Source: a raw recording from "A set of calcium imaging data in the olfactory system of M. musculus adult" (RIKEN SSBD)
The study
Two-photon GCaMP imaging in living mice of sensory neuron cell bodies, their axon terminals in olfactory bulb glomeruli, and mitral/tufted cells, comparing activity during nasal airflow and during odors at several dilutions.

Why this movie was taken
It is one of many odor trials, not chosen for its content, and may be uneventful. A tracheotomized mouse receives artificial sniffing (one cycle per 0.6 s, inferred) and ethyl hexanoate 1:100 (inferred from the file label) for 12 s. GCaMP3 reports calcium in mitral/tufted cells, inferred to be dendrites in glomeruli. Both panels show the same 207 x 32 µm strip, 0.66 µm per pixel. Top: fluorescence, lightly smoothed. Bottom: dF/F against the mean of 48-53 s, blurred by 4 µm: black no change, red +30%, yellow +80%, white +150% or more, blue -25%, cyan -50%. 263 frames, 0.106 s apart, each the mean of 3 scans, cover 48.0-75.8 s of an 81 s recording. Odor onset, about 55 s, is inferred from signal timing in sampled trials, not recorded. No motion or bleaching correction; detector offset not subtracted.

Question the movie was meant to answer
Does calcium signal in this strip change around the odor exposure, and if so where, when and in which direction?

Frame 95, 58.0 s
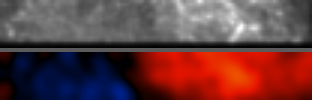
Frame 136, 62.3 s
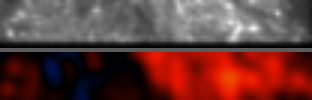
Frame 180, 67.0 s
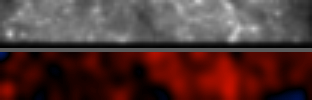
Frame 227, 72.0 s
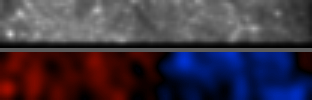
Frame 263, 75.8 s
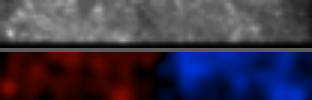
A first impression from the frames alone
Mitral/tufted dendrites silent during odor give a strong territory-wide off-response. Seen: this territory stays within about 5% of baseline for 12 s of odor. It then takes up calcium from 67.1 s, reaches about 34% at 68.5 s and fades to about 10% by 70.2 s, while the active territory misses its next pulse. The rise fills the territory and largely stops at the dim gap, with no visible tissue jump. Known: odor-inhibited bulb cells can rebound, and some mitral/tufted cells signal a concentration fall. Inference: two adjacent glomeruli mark the start and the end of one odor. The cause may be rebound of sensory neurons or tufts, disinhibition, or excitation by a low residual concentration.

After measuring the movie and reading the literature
Glomerulus quieted by odor brightens when odor ends
In one spot of one mouse's smell center, a patch of output-neuron branches that loses most of its sniffing rhythm during a 12-second odor brightens by about a third within about one sniff of the odor response ending next door, in four of four trials; why it does so was not tested.

Two things are missing and cannot be supplied from these movies: trials with other odor durations and trials with a blank valve switch. The four movies share one field, odor and dilution. What follows is a reliable event in one place, with an untested cause.

The strip holds two territories of mitral/tufted dendrites separated by a dim gap, probably two glomeruli (inference). In clean air both fluctuate with the artificial sniff, period 0.60 s, nearly in phase. At odor onset the right side jumps within one sniff and pulses strongly. On the left, sniff-rate amplitude falls from 2.4-3.4% to 0.6-1.0% in four of four trials and is 3.2-4.5% late after odor. In 5-s windows every odor value lies below every pre-odor value, and the part farthest from the right side behaves alike, so scattered light is not the whole story. The mean barely falls: 1-8% below the preceding 2 s, comparable to frame noise. 'Silent' in the first reader's title is thus better put as having lost most of its sniff peaks.

In the main movie the left side crosses threshold at 67.08 s, 0.4 s after the right side's last pulse, averages +34% at 67.2-68.5 s, and is +8-11% after 70 s, while the right falls 7-12% below baseline. Nearly every left pixel takes part and no right pixel does. The other three trials give +38%, +38% and +41%. Registration changes nothing. Averaging three scans, smoothing and excerpting cannot make one side rise as the other falls, though the excerpt ends before full recovery.

The best reading is suppression followed by rebound or release, about 65%. Evidence against it: the small mean dip, and a climb to +7-10% before offset in three of four trials, which means that some of the rise precedes offset. Glutamate imaging ties most M/T suppression to reduced excitatory drive; GABA-B block leaves suppression in place and glutamate blockers remove it. These do not settle where it arises here. A low residual concentration exciting a non-monotonic glomerulus remains a serious rival; no left transient appears at onset, but the onset may be too fast to show one. A valve artefact is unlikely but not excluded.

Off-responses are known in mitral cells, though not found in external tufted cells (PMC4219419), in juxtaglomerular cells with a duration control, and in M/T cells signalling concentration decrements. Rebound in tufted cells is cited. What may be new is the coherent whole-territory form joined to reversible loss of airflow rhythm. The probable source, Iwata et al. 2017 (cited), could not be read and may show it.

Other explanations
The first two overlap the main explanation and each other; they concern its site. 
1. Sensory-neuron origin: odor inhibits the L receptor's airflow-driven activity and the afferents rebound. About 30%. For: loss of sniff rhythm; M/T calcium suppression is nearly always accompanied by glutamate suppression (PMC8059884). Against or missing: no axon movie of this glomerulus. 
2. Inhibition within the bulb, then disinhibition. About 30%. For: L and R change oppositely, and L creeps up as R's response declines. M/T suppression persisted under GABA-B block and vanished with glutamate blockers (PMC8578712). Against: PMC8059884 found little evidence for suppression by lateral inhibition; simple release predicts a return to baseline, not 30-40% above it; adjacency is not causation. 
3. Excitation of L by a low residual concentration, with a non-monotonic response. About 22%. For: decay over 1.5-4 s (loose fits); small mean dip; non-monotonic M/T glomeruli are reported (PMC11908152). Against, weakly: L shows no onset transient (maximum +1.4% or less at 55-56.5 s in any trial), but that edge may be too fast. 
4. Valve or airflow change at switch-off. About 10%. For: no blank trial; stimulus times unrecorded. Against: L rises while R falls, and L shows no rise at onset. 
5. Movement, focus or display artefact. Under 2%: opposite signs in one frame, registration changes nothing, 4 of 4 trials.

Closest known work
All were opened as passages around search words, not read in full. 
Nearest: PMC4219419 (opened), two-photon calcium imaging: mitral cells 'occasionally showed off-responses', none in almost 1000 external tufted cell-odor pairs. Same: calcium off-responses in mouse bulb output neurons. Differs: cell bodies; here a whole dendritic territory with loss and return of the airflow rhythm. 
PMC3578271 (opened): OFF responses in juxtaglomerular neurons whose latency tracked odor duration. Same: calcium rise at offset. Differs: cell type, and they ran the duration control that is missing here. 
PMC6397952 (opened): some M/T cells respond to concentration decrements. Same: output cells signal a fall. Differs: spikes, concentration steps. 
PMC8059884 (opened) and PMC8578712 (opened): suppression in M/T glomeruli and its causes. Differs: the passages read do not describe an offset rebound. 
PMC8127944 (opened): cites Cavarretta 2018 for rebound excitation in tufted cells after inhibition. 
PMC11908152 (opened): non-monotonic M/T glomeruli. 
PMC3610170 (opened): offset sniff bursts can give apparent off-responses in awake mice; this preparation used artificial sniffing. 
Left as possibly new: the coherent whole-territory off-response joined to reversible loss of airflow rhythm, in one field. Iwata 2017 was not available and may contain it.

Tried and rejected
Motion: slow drift, at most a 1-px change at offset; registration leaves the rise. First registration script failed on an argument. Saturation 0.03%; no duplicate frames. Averaging and excerpting: each frame is the mean of 3 scans (0.106 s), short against the 0.6 s sniff, and applies equally to L and R, so it cannot create an L-only rise; the fixed-contrast gray panel was measured rather than the dF/F colours, so baseline choice and blur do not create it. The unsubtracted offset makes dF/F too small, not too large. The excerpt stops at 75.8 of 81 s, so full recovery is unseen, and display smoothing limits the sharpness of the edge. Bleaching cannot raise L. Scatter from R as the reason for rhythm loss: rejected as sole cause, since the far part of L shows it too. Positive control: the same code recovers R's obvious onset and pulses. Withdrawn from my first draft: a clear fall of the mean below baseline; in the main movie it is only 1.1% below the preceding 2 s. Rhythm in the 3 s just after offset is poorly resolved (noise p95 0.019-0.039 against 0.020-0.036). R's 'missed pulse' is simply the end of its odor drive; R's own rhythm is also smaller after odor (2.6-3.3%) than before (4.8-6.8%).

